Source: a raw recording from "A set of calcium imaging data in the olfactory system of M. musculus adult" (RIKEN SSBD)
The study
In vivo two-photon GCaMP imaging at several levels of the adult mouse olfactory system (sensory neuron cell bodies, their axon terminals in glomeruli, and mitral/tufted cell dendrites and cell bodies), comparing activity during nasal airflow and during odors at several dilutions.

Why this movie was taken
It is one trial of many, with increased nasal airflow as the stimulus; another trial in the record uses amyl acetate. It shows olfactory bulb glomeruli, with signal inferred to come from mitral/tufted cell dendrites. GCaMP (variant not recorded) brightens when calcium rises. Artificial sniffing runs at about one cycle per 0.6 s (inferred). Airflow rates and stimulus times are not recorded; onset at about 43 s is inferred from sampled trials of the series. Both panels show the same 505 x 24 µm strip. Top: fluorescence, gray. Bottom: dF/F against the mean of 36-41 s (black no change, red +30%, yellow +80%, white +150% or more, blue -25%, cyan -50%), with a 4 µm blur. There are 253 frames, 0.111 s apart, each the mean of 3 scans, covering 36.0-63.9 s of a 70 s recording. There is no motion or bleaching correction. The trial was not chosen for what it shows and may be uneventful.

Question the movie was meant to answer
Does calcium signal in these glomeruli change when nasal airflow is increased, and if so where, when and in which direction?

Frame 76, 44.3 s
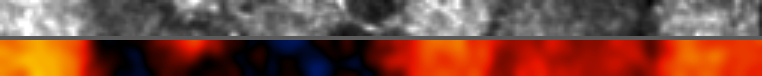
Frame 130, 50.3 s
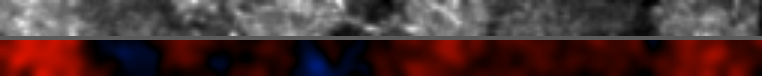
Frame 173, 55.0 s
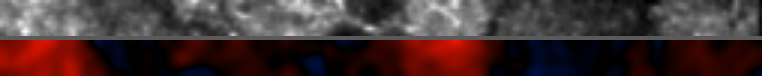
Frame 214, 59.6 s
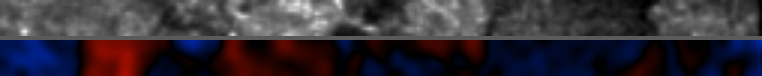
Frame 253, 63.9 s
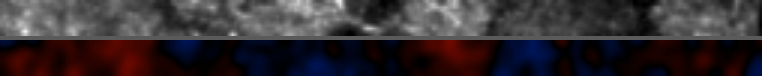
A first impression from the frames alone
Slow calcium rise after the airflow response ends, with little sniff rhythm, in a patch not held excited during airflow. Frames: the patch is near baseline through most of the response, starts rising at about 55.9 s as neighbours collapse, reaches about 20% near 57.2 s and is still about 9% high at 63.9 s. It has a sharp border and little 0.6 s modulation, although sniff rhythm persists in other patches. Knowledge: off responses to odors are described in juxtaglomerular neurons (PMC3578271), and airflow alone is a different stimulus. Inference: a rise over about 1.3 s that lasts 8 s looks less like sniff-locked sensory drive than like sustained rebound, slow disinhibition, or signal from another cell type in the patch. The notes report a rise in the same patch after the amyl acetate response, which suggests it depends on the end of the stimulus and not on its identity.

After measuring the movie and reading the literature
A bulb patch brightens when airflow response ends
In one recording from a mouse's smell centre, a small patch that stays near its resting level through most of a period of stronger nasal airflow brightens as that response ends and stays bright for at least seven seconds; it also brightens after an odor, but then so does most of the imaged strip.

The cause of this rise could not be tested: there is one airflow trial, one duration, one strip and no manipulation. What is seen is solid. When the airflow response ended, a patch against the left-end glomerulus brightened from +0.004 to +0.39 on the gray panel, or about 17% in the colour panel, and stayed up to the end of the excerpt. All 168 of its 168 pixels rose, and the step was seven times any seen away from stimulus edges. In airflow 7 of 25 blocks ended above baseline while the rest stayed near or below it.

Could the processing have made it? Averaging three scans cannot create a seven-second rise. Dividing by a 36-41 s baseline matters little, because the patch had the same absolute level late in airflow (0.2101 and 0.2108) and rose to 0.293. Black-level clipping inflates percentages but not direction. The excerpt stops at 63.9 s, so the full duration is unknown. A single plane without a reference dye leaves axial movement open; lateral movement is too small.

The first description needs correcting. The patch flashes briefly at onset. Its rise is about as fast as the neighbour's fall. Its sniff rhythm continues at similar amplitude (0.054 before, 0.046 after). A second patch rises too.

The amyl acetate trial repeats the rise, but 21 of 25 blocks rise there, so it supports a general post-stimulus overshoot more than a special patch. Release from inhibition remains the leading reading, at about 45%. All suppressed blocks in airflow overshot (2 of 2), as did 12 of 13 in odor. Against it, 5 of 23 unsuppressed blocks overshot in airflow, including this patch, and 9 of 12 in odor. The mirror relation with the left glomerulus weakens on detrending (-0.47, p 0.07 in airflow) and is absent or reversed during stimulation. The lag behind that glomerulus also differs between trials. Renewed sensory drive or another cell type is possible, and suppression in these dendrites may reflect reduced input.

Off responses to odor are known. The nearest paper opened, PMC3578271, found OFF responses in 2% of 91 glomerular regions, and rebound in 4 of 7 inhibited cells. What is left as new is one local offset rise after airflow without named odor. I found no readable report of that, but the likely source paper (Iwata et al. 2017) and Wu et al. 2017 could not be read.

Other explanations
1. Renewed or altered sensory drive after the flow step, or a nasal/respiratory change. About 20%. For: P keeps its own sniff phase; unsuppressed blocks overshoot. Against: its rhythm does not grow with the rise (0.068 during, 0.046 after).
2. Slow signal from other elements in the patch (juxtaglomerular interneurons, glia, centrifugal fibres). About 18%. For: long pedestal without added rhythm; the off map correlates only 0.18 with resting brightness. Against: indicator inferred to be in mitral/tufted cells; no somata resolved in a 24 µm strip.
3. Broad post-stimulus state or baseline shift, or a fixed-clock event. About 8%. For: 21 of 25 blocks rise after odor; both offsets fall near 55 s. Against: in airflow the rise is confined to 7 of 25 blocks while the others stay near or below baseline.
4. Axial focus change. About 5%. For: texture correlation falls to 0.98. Against: similar texture change during airflow without a rise; sharp-edged, opposite-sign changes side by side. Not excluded without a reference dye.
5. Hemodynamic change. About 4%. Against: P flat while A was most active; a ~17% rise with a 16 µm edge is large for absorption (inference).
6. Optical spill from A. Excluded: opposite sign.

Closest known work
NEAREST OPENED: PMC3578271, two-photon calcium imaging of mouse juxtaglomerular neurons. Same: rises at odor offset whose latency follows stimulus duration; of 91 responding glomerular regions 2% were OFF and 11% inhibited; 4 of 7 inhibited cells rebounded. Differs: odor, synthetic dye, mostly cell bodies. Left as new: only that a local offset rise also follows an airflow step without named odor, in one trial.
PMC4219419 (opened): mitral cells occasionally give odor off responses, tufted cells none in almost 1000 cell-odor pairs, glomerular interneurons rarely.
PMC6397952 (opened): a subset of mitral/tufted cells signals concentration increments or decrements, ON/OFF-like, at constant total airflow; so decrement, but of odor.
PMC3027679 (opened): rat mitral/tufted spontaneous activity under flow-rate changes with deodorized air; passages read report no offset rebound.
PMC8127944 (opened): mitral/tufted glomeruli; allows 1 s after the plume for rebound.
PMC8059884 (opened): suppressed calcium mostly matches suppressed glutamate input, against assuming lateral inhibition.
PMC13116878, PMC12506969 (opened): airflow drives or informs bulb activity; no offset in passages read.
PMC5719977, PMC11908152 (opened): no offset result in passages read.
PMC6596515 (Wu et al. 2017) and PMC4633092: not in the open collection.

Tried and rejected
Lateral motion: too small. Spill from A: wrong sign. Drift: largest step elsewhere seven-fold smaller. 'Slow rise' as a diagnostic: rejected, similar to the neighbour's fall. 'Little sniff rhythm' as evidence against synaptic drive: weakened, rhythm similar before and after. 'Unique to this patch': rejected, 7 of 25 blocks. My own earlier claim that P mirrors A: narrowed, since it fails during stimulation and is partly a shared slow trend. My own earlier claim that overshoot follows suppression: narrowed, since unsuppressed blocks overshoot too. A fixed lag behind A: rejected, 0.9 s in airflow and 0.2 s in odor. Clock time against stimulus offset: not testable.

